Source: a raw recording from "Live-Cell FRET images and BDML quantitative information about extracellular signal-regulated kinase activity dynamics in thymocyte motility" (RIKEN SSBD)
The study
Two-photon time-lapse imaging of mouse T-lineage cells carrying a nuclear FRET biosensor for ERK activity (Lck-EKAREV-NLS), in a lymph node, an explanted thymic lobe and thymic slices, to study ERK activity and thymocyte motility.

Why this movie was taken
It is one of several cortex recordings of sorted CD4/CD8 double-positive thymocytes seeded onto a living, unlabelled C57BL/6 thymic slice. This is a control without MEK inhibitor; other recordings, made on different dates, use cells pretreated with U0126. Single panel: green, CFP + FRET channels; magenta, red-channel autofluorescence; blue, probably collagen second harmonic (channel identities inferred). Labelled thymocytes are few, smooth green discs about 5-7 µm across. White or magenta bodies (dendritic cells according to the paper) and green specks or granular clusters are inferred to be host autofluorescence. Colour and brightness do not report ERK activity here. Excitation 840 nm; maximum projection of 11 planes 3 µm apart, so cells can enter or leave in depth. 60 frames, about 31.3 s apart, 0 to 30.8 min; field 169 µm wide, 0.265 µm per pixel. Background subtracted, lightly smoothed, fixed contrast; drift is not corrected.

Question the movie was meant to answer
How, if at all, do untreated double-positive thymocytes move within the thymic cortex?

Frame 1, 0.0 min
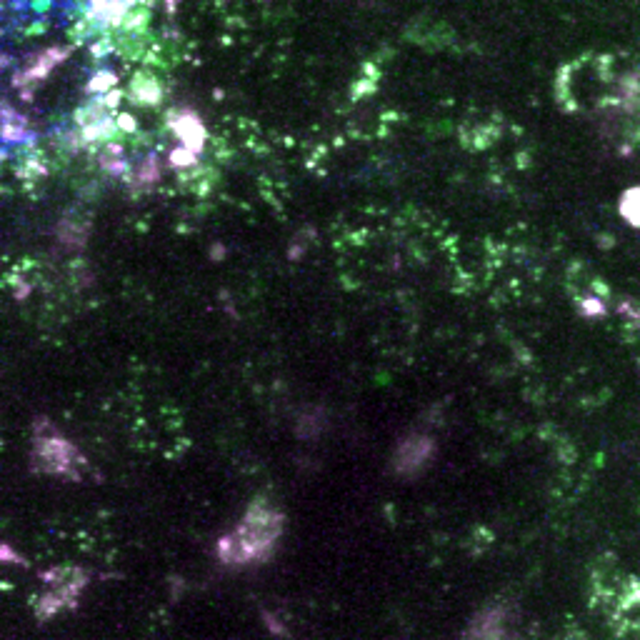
The thymic cortex is a crowd of immature thymocytes packed into a mesh of cortical epithelial cells, with macrophages and dendritic cells among them. Double-positive thymocytes normally crawl through this mesh by actomyosin-driven motility, and in other thymic imaging they mostly follow meandering paths at a few micrometres per minute. Crawling lets each T-cell receptor sample self-peptide–MHC. Weak signals, relayed partly through Ras–MEK–ERK, support survival and positive selection; selected cells then upregulate CCR7 and move toward the medulla. With MEK left uninhibited, this recording asks how double-positive cells move at baseline, for comparison with U0126-treated cells.

At the start, only a few seeded thymocytes are recognisable: probable biosensor-labelled nuclei appear as small, smooth discs, one alone in a dark stretch of cortex and a fainter one beside a granular host cell. The dark areas are probably full of unlabelled host thymocytes rather than empty. Host cells supply most of the signal: granular clusters and rings suggest lysosome- or lipofuscin-laden macrophages or stroma, and larger bodies are probably dendritic cells. Probable collagen in one corner may mark capsule, septum or a vessel. One frame cannot show whether the thymocytes are crawling or paused, and since the label is nuclear, it hides their protrusions.

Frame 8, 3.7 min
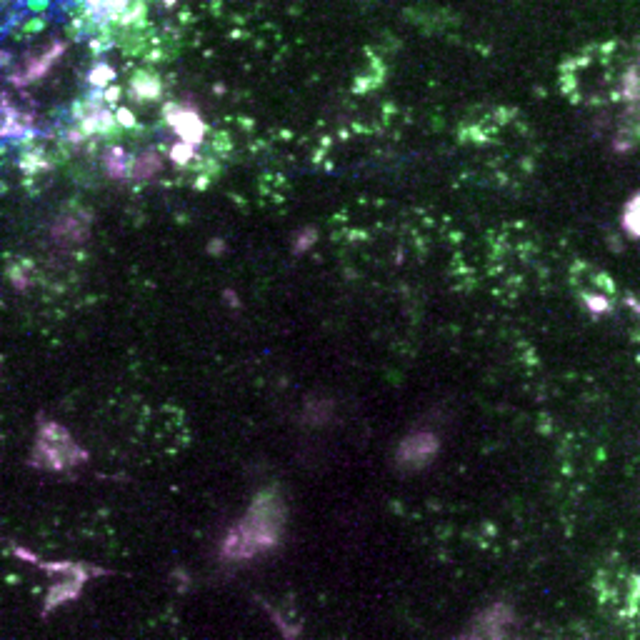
The few double-positive thymocytes recognisable here are barely migrating. The isolated one creeps about 2-3 µm in 3.7 minutes, mostly after the first minute. Neighbouring host cells shift by about 1 µm, so its own net movement is perhaps 2 µm, well below the crawling speeds reported elsewhere. The fainter one beside the granular host cell moves only about as far as that host. Such slowness could reflect tight packing, a pause, or adhesion during self-peptide–MHC sampling; none of these can be separated here, and a nuclear label misses protrusions probing from a stationary cell.

The host tissue looks more active. One probable dendritic cell near the tissue's lower edge in view goes from a compact body to a branched shape with a process reaching past it, as if extending dendrites. Part of this may be a depth shift, because another large body loses its granular detail meanwhile. Granules rearrange within clusters that stay in place, consistent with lysosome transport inside resident macrophages or stroma.

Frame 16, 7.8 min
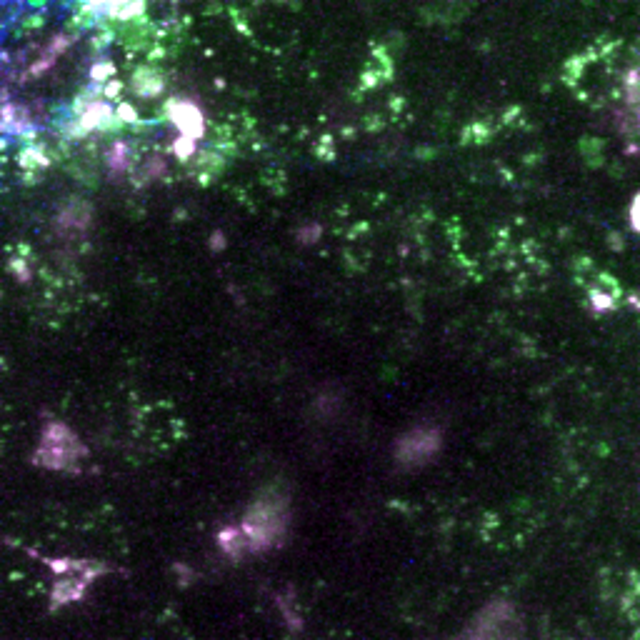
The recognisable double-positive thymocytes stay put, while other cells around them move. The isolated thymocyte still wanders only about 2 µm relative to host tissue, so its slowness looks like sustained arrest or confinement, perhaps adhesion to a peptide–MHC-bearing cell. The fainter one keeps its place beside its granular host, becoming barely detectable at 7.8 minutes. A third probable nucleus surfaces near the lower granular host cells from 4.2 minutes and shifts only about 3 µm.

The rapid change comes from the dark gap beside the large host bodies at the tissue edge. An irregular cell or cells appear there at about 5 minutes, then shift by as much as 7-10 µm in half a minute, ending as a two-lobed patch roughly 10 µm across. These are probably not seeded thymocytes: they are larger and uneven, and they carry red-channel autofluorescence in much the same proportion as host granules, whereas labelled nuclei carry almost none. A wandering macrophage or granulocyte is a possible identity, though changing depth could mimic some of the movement. A similar host-like patch appears about 9 µm from the fainter thymocyte at 7.8 minutes.

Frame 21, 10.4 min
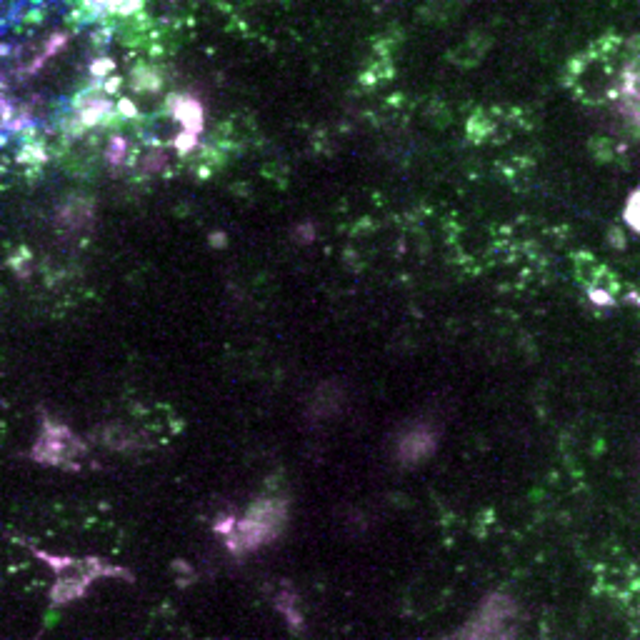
The double-positive thymocytes remain largely parked, and the isolated one is fading rather than clearly crawling away. It hardly moves until 9.4 minutes, shifts about 4 µm in half a minute, then becomes a barely detectable trace close to its old site by 10.4. A step followed by sinking in depth, or slow focal drift, would explain this, since hollow host outlines fade in elsewhere.

The fainter thymocyte is still beside its granular host at 8.4 minutes, when the separate host-like patch is also visible about 9 µm away. The thymocyte therefore was not released; it holds within about 1-2 µm. The nucleus near the lower granular host cells makes small steps of up to 2-3 µm, as if exploring locally.

Another thymocyte emerges beside the branched dendritic cell from about 9 minutes and lies roughly 3 µm farther from its body by 10.4. The contact could allow self-peptide–MHC sampling, but a projection cannot prove that they touch. In the dark gap, the lobed, probably autofluorescent host group deforms with little net progress.

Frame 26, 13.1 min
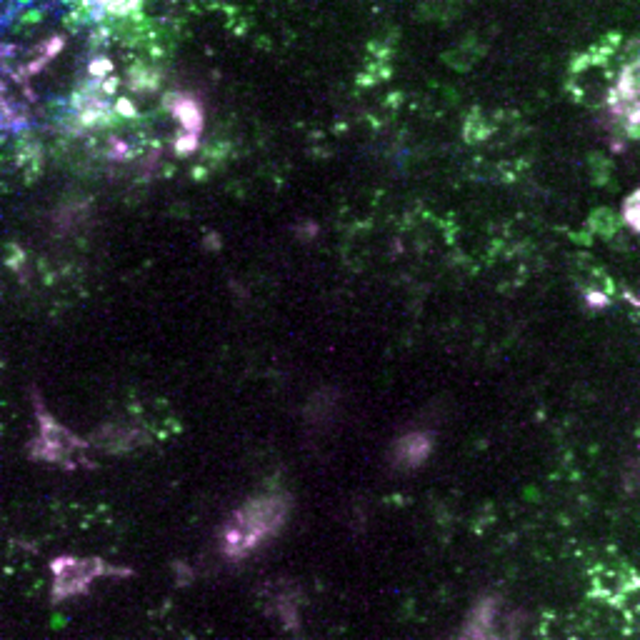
The double-positive thymocytes split between parked cells and a short burst. The one beside the branched dendritic cell stays within about 3 µm, as does the round nucleus near the lower granular host cells. The first holds its place while the dendritic cell loses a long process between 11.0 and 11.5 minutes, so its pause does not depend on that arm; other contacts, or crowding, could hold it. A faint trace of the isolated thymocyte remains in its dark stretch, moving little.

The faint thymocyte beside the upper granular host cluster, parked there since the start, rests until 12.0 minutes, then moves roughly 8 µm away in the next minute. That fits release from a pause into actomyosin-driven crawling.

In the dark gap, the two-lobed host-like patch shifts about 5 µm between 11.0 and 11.5 minutes, then stays. At 13.1 a large lobed cell with a trailing lobe abruptly appears about 14 µm away, beside the bright host body. It has the same mixed autofluorescence, so it is probably another host cell, arriving from a different depth or moving through the tissue; it says nothing about thymocyte motility.

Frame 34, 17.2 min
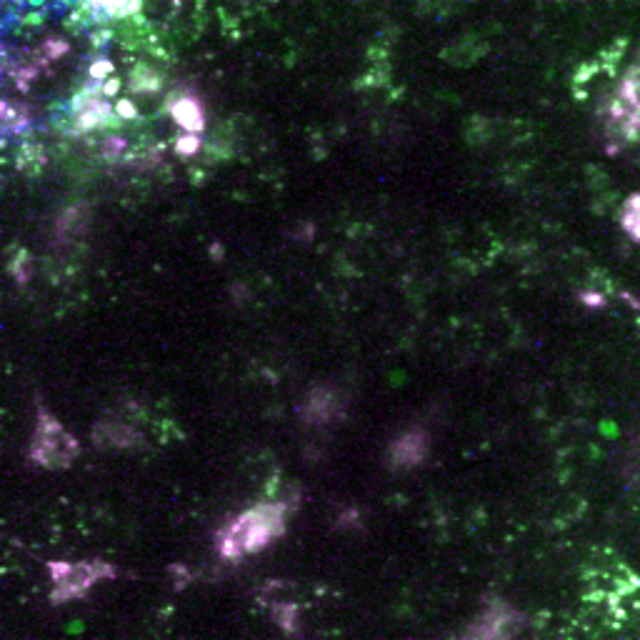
A parked double-positive thymocyte breaks into a run, strengthening the stop-and-go reading. The round nucleus near the lower granular host cells hardly moves until 13.6 minutes, creeps about 6 µm by 15.1, then accelerates to end roughly 27 µm from its start, a net average near 7.5 µm/min. Its last step covers about 12 µm in half a minute. It can be followed in every frame, and the small body it passes is a near-stationary one present since the beginning, so an identity swap is unlikely. Loss of adhesion followed by actomyosin-driven crawling would explain this, with ERK still free to act, though the movie cannot show that ERK is required.

Other thymocytes stay local. The one beside the branched dendritic cell creeps about 5 µm over the interval. The one that left the upper granular cluster has parked again and shifts only about 1-2 µm. The isolated thymocyte, almost invisible by 15.7 minutes, brightens again at 16.2 within about 3 µm of its faint trace. In the dark gap, the two lobed host-like groups converge by 15.1 minutes, then stay side by side. At 17.2, host granules dim while a large dendritic cell brightens, so a depth shift probably contributes to last-frame changes.

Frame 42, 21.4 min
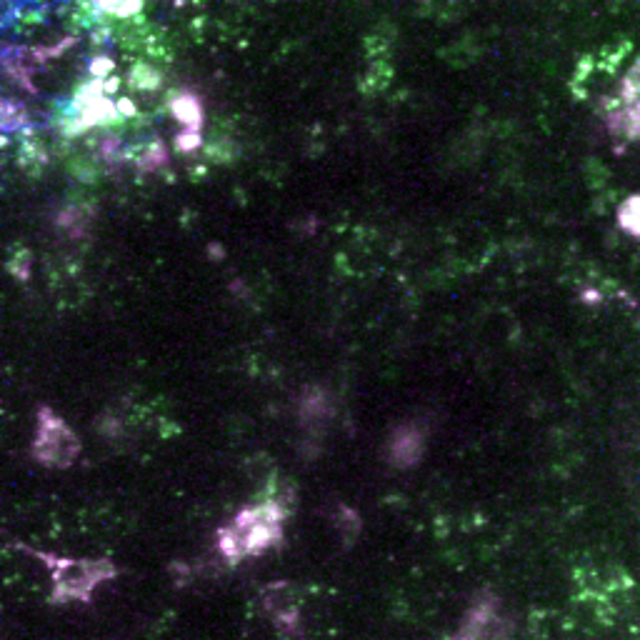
The running double-positive thymocyte makes one more burst and then probably leaves the field. Between 17.2 and 17.7 minutes its nucleus shifts about 10 µm, continuing roughly the same way, while nearby host cells barely move. It reaches the field edge and is missing by 18.3. This supports active crawling, probably actomyosin-driven, with brief speeds near 20 µm/min; such peaks are far above its average.

The isolated thymocyte in the dark stretch behaves differently: it dims after 17.7 but remains faintly detectable within about 2-3 µm, more like slight sinking or a focal shift than a sideways run. The thymocyte near the branched dendritic cell creeps about 3 µm to the field border, is cut by it at 20.3 and gone by 20.9, so it probably crossed out of view. The one beyond the upper granular cluster fades by 18.8 as that cluster also loses detail, a probable depth effect. The lobed host-like group in the dark gap stays local.

Host cells keep their positions but reshape. The branched dendritic cell shows a clearer long process, consistent with dendrite remodelling, though depth changes may contribute. Few seeded cells remain to judge motility.

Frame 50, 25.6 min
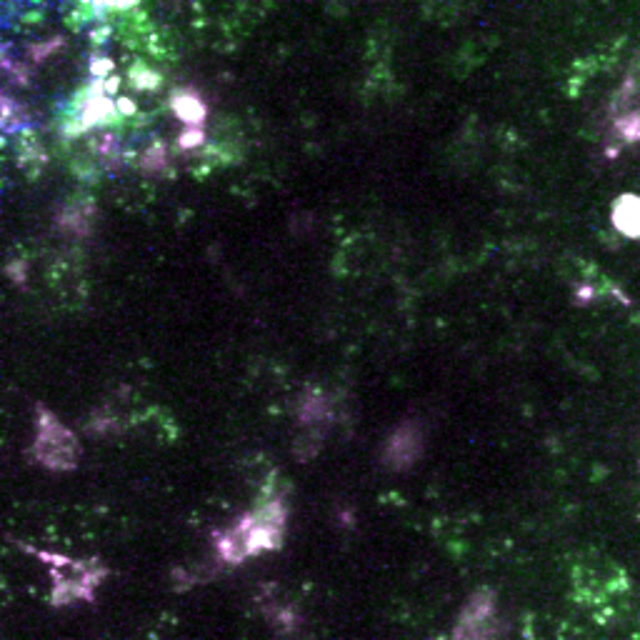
The remaining double-positive thymocytes show no clear run in this interval. The isolated one stays dim but recognisable in its dark stretch near the oval dendritic cell, shifting within about 3 µm, so its long hold fits confinement by adhesion or packing rather than a brief pause.

A small, smooth patch surfaces in the lower tissue at 23.0 minutes, possibly another labelled nucleus, although it carries more red-channel signal than the clear ones and lies beside host granules. It drifts only about 3 µm by 25.1, then dims, adding one possible parked cell.

The lobed host-like group in the gap between the edge dendritic cell and the bright round host body changes outline but stays within a few micrometres until 24.5 minutes and is missing by 25.1. The round body becomes brighter and fuller around then and neighbouring host cells change detail, so a depth shift could have hidden the group; it may also have moved away.

The branched dendritic cell keeps its long process while its body becomes more broken up, through remodelling or changing depth. The round host body's brightening does not by itself indicate activation or death.

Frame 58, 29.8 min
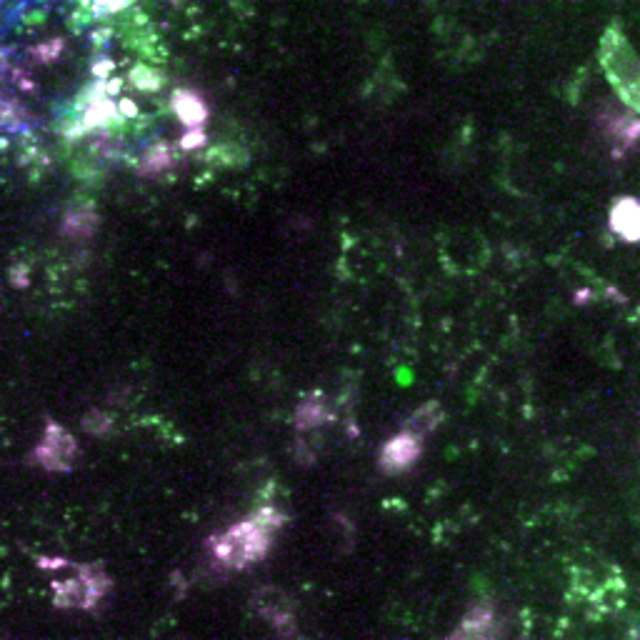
The double-positive thymocytes show both phases again, with a firm pause and crawling side by side. Near the oval dendritic cell, the long-parked thymocyte is faintly present at 25.6 minutes and becomes bright and round from 27.7, yet stays within about 2-3 µm. The dendritic cell and surrounding granular host cells sharpen at the same time, so the nucleus probably came more fully into the imaged depth, by focal shift or its own vertical movement. Its hold fits adhesion or tight packing.

A fainter nucleus nearby moves roughly 9 µm between 27.1 and 29.8 minutes, a mean of 3-4 µm/min, below the 6-8 µm/min reported for thymocytes before selection (PMC4528182). More than half of that comes in one step of 5-6 µm between 27.7 and 28.2, so this too looks like a short burst within slow movement. Another faint nucleus surfaces beyond the dendritic cell and stays local. The lower patch, if it is the same body and a labelled nucleus, moves about 11 µm over the interval and slows beside another dendritic cell.

The dendritic cell's apparent new process may be revealed by depth. A large elongated host cell appears at the field edge by 26.1 and stays; it is probably a macrophage or stromal cell.

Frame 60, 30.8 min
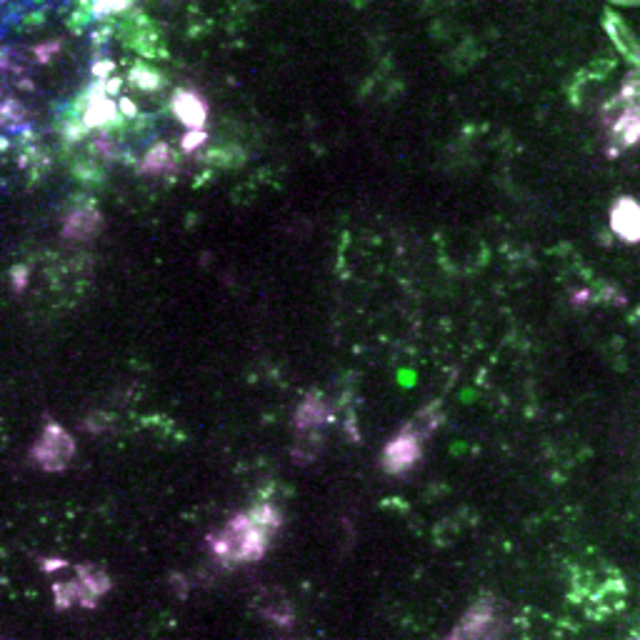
The double-positive thymocytes end the recording mostly parked. The bright nucleus near the oval dendritic cell shifts less than 1 µm in the last minute, and two fainter nuclei beyond that cell move only about 1-3 µm each. If one of these is the earlier creeper, it has slowed again. The bright one appears to be the isolated thymocyte seen at the start: a nucleus stays at this site, dim or bright, through almost the whole half hour, within about 8 µm. The lower patch beside another dendritic cell is gone by 30.3 minutes; it may have changed depth or crawled off.

The oval dendritic cell shows a thin process reaching some 10 µm farther by 30.8 minutes, passing close to a faint nucleus in projection. Parts of that process were already visible at 29.2, and the elongated edge cell changes outline in the same last frame, so a depth shift is at least as likely as new growth.

Overall, untreated cells move in a stop-and-go way: long pauses, often near host cells, broken by occasional bursts. Few, short tracks prevent a reliable mean speed, and ERK's role needs the U0126 comparison.

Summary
Double-positive thymocytes search the cortex for self-peptide–MHC by crawling between packed neighbours. Here the few labelled nuclei mostly held place and occasionally moved. One isolated thymocyte near the oval dendritic cell stayed within about 8 µm for almost the whole 30.8 min, dimming and brightening with depth. A faint one beside a granular host cluster rested until 12.0 min, moved about 8 µm in a minute and parked again. Between 13.6 and 17.7 min another parked nucleus ran about 37 µm and left the field. No clear run was seen from 21.4 to 25.6 min. Later, one nucleus moved about 9 µm (27.1-29.8 min) beside the parked one. The larger lobed cells that shifted by up to 7-10 µm per frame in a gap at the tissue edge are probably autofluorescent host cells, not seeded thymocytes. The label does not show what drives the thymocytes; actomyosin crawling is the likely motor. Most resident macrophages, stroma and dendritic cells kept their positions while granules and processes changed. Some of those changes, and many appearances and losses of nuclei, probably reflect depth.

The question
Partly. Untreated double-positive thymocytes do move in this cortex, probably in a stop-and-go way: pauses of minutes or longer, with occasional bursts. The best evidence is the 13.6-17.7 min run, averaging about 7.5 µm/min to 17.2 min and peaking above 20 µm/min while nearby host cells barely moved. The 12.0-13.1 min departure and the 27.1-29.8 min movement at 3-4 µm/min are weaker support. The average run speed resembles the 6-8 µm/min reported for thymocytes before selection (PMC4528182), but most cells here were slower. The isolated thymocyte shows pausing. Few cells, short tracks, depth losses and uncorrected drift prevent a reliable mean speed or path shape. The movie cannot show whether ERK controls motility; that requires the U0126 recordings.

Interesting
1. One thymocyte seems confined to a single dark stretch throughout, a nucleus being detectable there in most frames even when faint. In thymic slices, added cognate peptide arrests cortical thymocytes within minutes (PMC3660248); antigen contact, tight packing or poor cell condition could each hold this one. Confidence: moderate to high that it is one cell, low for the cause. Test: deeper stacks with a calcium reporter and a membrane label.

2. Irregular autofluorescent cells about 10 µm across appear, reshape and shift near the tissue edge between 5 and 24.5 min. They may be wandering macrophages or granulocytes, and could be mistaken for motile thymocytes. Confidence: moderate to high that they are host cells, low for type. Test: image an unseeded slice, then stain for macrophage and granulocyte markers.

3. The branched dendritic cell shows a long process at about 4-11 min and again from about 19 min, but it is faint between and fragmented at 30.8. It may repeatedly extend dendrites to sample neighbours. Confidence: low to moderate, because depth shifts could mimic this. Test: membrane-labelled dendritic cells, imaged in 3D with drift correction.

4. Several parked nuclei lie near host cells, which could mean adhesion or antigen-dependent stopping. Confidence: low, since host cells are everywhere. Test: compare pause sites with randomised positions, then use MHC-deficient slices or integrin blockade.

